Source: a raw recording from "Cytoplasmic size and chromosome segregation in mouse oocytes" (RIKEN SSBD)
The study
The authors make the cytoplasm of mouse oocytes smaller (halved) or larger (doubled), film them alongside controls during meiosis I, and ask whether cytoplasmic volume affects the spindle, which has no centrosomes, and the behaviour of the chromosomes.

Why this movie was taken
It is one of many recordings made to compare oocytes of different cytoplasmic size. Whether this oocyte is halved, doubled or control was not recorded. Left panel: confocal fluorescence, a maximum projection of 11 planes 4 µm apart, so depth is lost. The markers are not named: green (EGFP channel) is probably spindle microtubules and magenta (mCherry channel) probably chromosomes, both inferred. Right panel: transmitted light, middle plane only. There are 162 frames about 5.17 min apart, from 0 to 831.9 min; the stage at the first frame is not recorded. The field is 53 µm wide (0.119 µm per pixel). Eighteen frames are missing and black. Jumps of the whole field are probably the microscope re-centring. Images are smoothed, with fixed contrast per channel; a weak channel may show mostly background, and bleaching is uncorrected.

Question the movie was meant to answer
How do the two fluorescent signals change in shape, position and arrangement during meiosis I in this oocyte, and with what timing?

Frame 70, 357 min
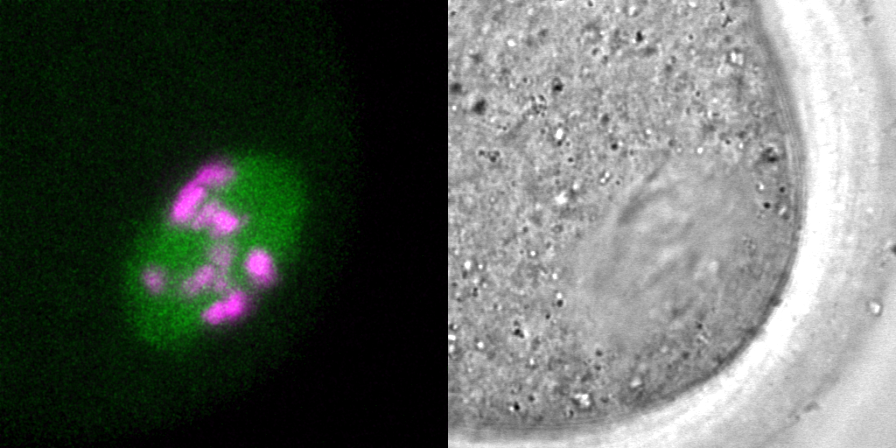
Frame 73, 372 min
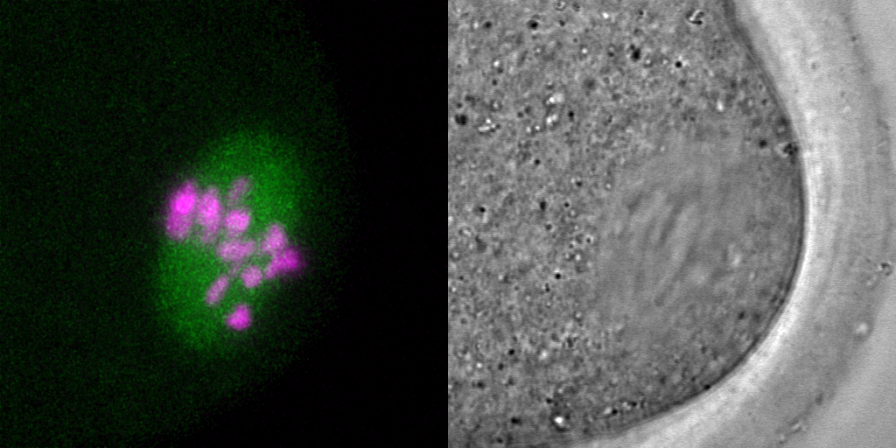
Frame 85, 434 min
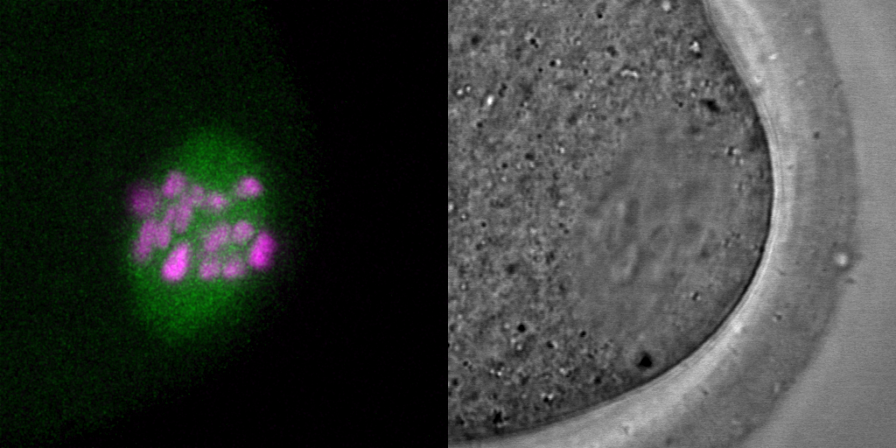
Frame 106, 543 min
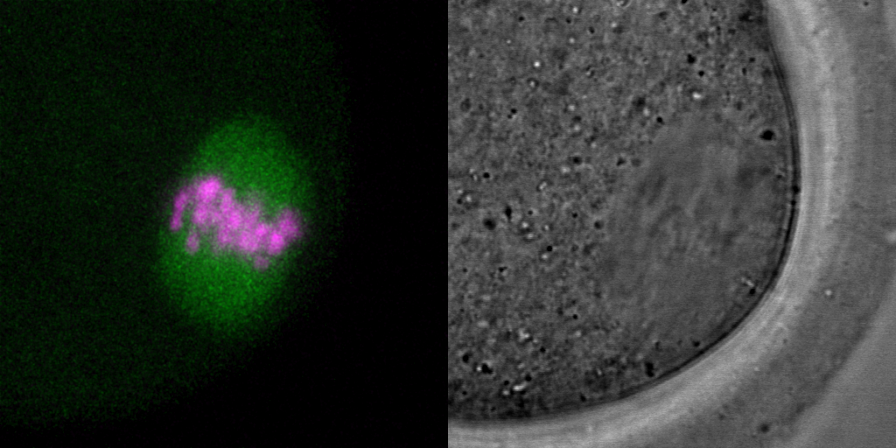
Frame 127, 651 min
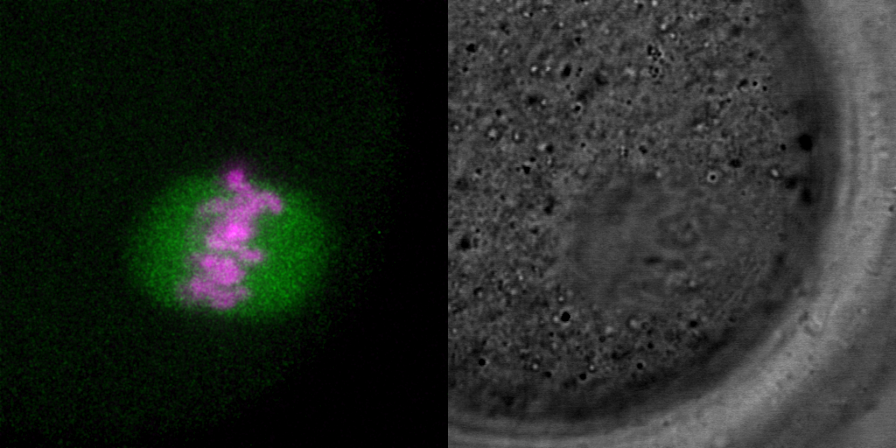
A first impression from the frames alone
Cortex bends sharply around the spindle lying parallel to it, then rounds up again before anaphase. Seen: from about 372 to 543 min the oocyte outline is flatter on either side and tightly curved next to the spindle. My rough fits by eye give a local radius of about 22-24 µm at 450-522 min, against about 33-36 µm early in the movie. By 615-651 min the same side is smoothly rounded again, with a fit near 37 µm. The rounding coincides with the spindle's turn toward the cortex, and no polar body exists yet. Established: spindle chromatin remodels the nearby cortex, and oocyte cortical tension changes during meiosis I. Inference: the cortex may be locally soft or pushed while the spindle lies against it, then lose that bulge when the spindle reorients, so bulging and relaxation may precede anaphase as a separate step. The notes describe the spindle-cortex distance but not this shape change. The main alternative is a roll of the oocyte or a change of focal plane; the edge is blurrier after 600 min.

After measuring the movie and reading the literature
Oocyte edge bends near spindle; rounding unclear
In one mouse oocyte the edge is sharply curved right beside the chromosome-separating spindle for about two hours, and the edge facing the spindle later becomes rounder, but whether the bend really disappears or only shifts aside could not be settled.

What could not be tested comes first. Only one transmitted-light plane exists, with no membrane, actin or tension marker, and this is one zona-intact oocyte. Cause is therefore untested.

Mouse oocytes lose cortical tension during meiosis I, and the softened surface is reported to deform, helping the spindle migrate. The reader saw this oocyte's edge bend tightly beside a spindle lying parallel to it, then round up before anaphase.

The bend is real. The edge nearest the spindle has a median radius of 22 µm in frames 84-110, with flanks of 44-51 µm. The tightest stretch lay within 5 µm of the spindle in 18 of 20 frames from 450 to 563 min, but in only 5 of 17 earlier frames. The faint green cytoplasm, projected through 40 µm of depth, shows the same bend, so a focal change did not create it. A projection keeps only the silhouette, however, so a turning uneven cell could look alike.

The rounding is half secure. Facing the spindle, radius climbs from 23.5 µm at 563 min to about 38 µm at 615 min as the spindle turns, and the green edge agrees. Yet transmitted light still shows a bend of 22-25 µm radius, 6-10 µm to one side, in 11 of 13 frames from 574 to 636 min. The green edge does not show it there, and the search I used favours tight values: it returned 16-26 µm in noisy frames 60-66 as well. Relaxation and sideways shift therefore remain about equally likely. The last frames before anaphase are too blurred, and the early round baseline was a different stretch of the cell.

The spindle passes near end-on while staying 12-14 µm from the edge, so it swivels in depth; the cell may have turned with it inside its coat. Specks on the coat stay in place by eye, arguing against cell and coat rolling together. The coat follows the cell outline, which is awkward for a spindle pushing alone.

None of three siblings repeats the bend at this strength. One shows a weak trend in 7 of 8 frames, one none at a larger gap, and one is pressed by a neighbour. They lack a visible thick zona, so they are not matched.

The source paper could not be opened; its abstract does not mention cortical shape. The nearest paper opened, PMC6168559, says metaphase spindles do not protrude the cortex even after long dwelling, and notes contrary reports. What is left is a curvature time course in one oocyte: a new case of a known kind.

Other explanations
1. A lasting non-spherical oocyte shape, with the spindle in its narrow end and the cell later turning inside the zona. For: tight values near the same side in frames 64-68 and an off-centre TL bend in 11 of 13 late frames; the spindle passes end-on; the bend was off-centre in 12 of 17 frames from 69 to 85. Against: centred in 18 of 20 frames from 88 to 110. About 0.4.
2. Whole oocyte plus zona rolling. Against: similar specks stay on the same stretch of zona in frames 74-118 (by eye, not tracked), and the cell-to-outer-zona distance grows from about 10 to 13 µm (rough trace). About 0.07.
3. Focal-plane change alone. For: the late edge is blurrier. Against: the depth-projected green edge shows the bend and its weakening. About 0.05 as whole cause; a contributor late.
4. External contact or zona confinement. For: no gap opens between cell and zona on the flanks, and a spindle is unlikely to bend a zona (inference). No neighbour is in the field, but most of the cell is outside it. Not excluded; overlaps with rival 1.
5. Actin-cap or myosin-ring protrusion: a molecular version of the best explanation, untestable here.

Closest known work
Nearest: PMC6168559 (opened by passages), mouse meiosis I. Its introduction notes conflicting views, some findings placing protrusion in metaphase I with a spindle parallel to the cortex (citing Elbaz 2010, not opened). Its own data say metaphase spindles do not induce protrusion even after long dwell at the cortex, and protrusion follows anaphase onset. Same: cortex shape near the spindle relative to anaphase. Differs: ours is a broad bend, not an outpocket. What is left as new is only a curvature time course in one oocyte, not seen in the passages read.
PMC4725770 (opened by passages): states that cortical tension falls in meiosis I and lets the cortex deform, aiding spindle migration. No curvature time course in the passages read.
PMC7125192 (opened by passages): spindle motion amplified by progressive cortex deformation; artificially extra-soft oocytes are strongly and stably misshapen. Differs: manipulated, not spindle-centred.
PMC8448345 and PMC3179692, both opened by passages: meiosis II protrusion and invagination, with a parallel spindle rotating after anaphase onset; in the former one protrusion collapses. Differs: meiosis II, after anaphase onset.
PMC3690527 (opened by passages): actin cap forms as the meiosis I spindle reaches the cortex; protrusion at anaphase.
PMC3832532 (abstract only): starfish animal-pole tension falls before and at bulge onset.

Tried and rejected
Averaging spindle-aligned green frames: noisy at ±10 µm (24.8-79.7 µm with no clean trend); only the ±14 µm fits trend, and those include 26.8 µm in frames 123-127, against rounding. A first edge trace without the green guide locked onto the nucleolus and granules. Outer-zona fits had residuals of 0.3-2 µm and gave no usable curvature. L24's lower-left oocyte could not be traced; by eye its edge looks bent near the spindle, but a neighbour presses there. My first reading, that the rounding is mostly the bend and spindle drifting apart, was withdrawn because the green edge does not show the offset bend.

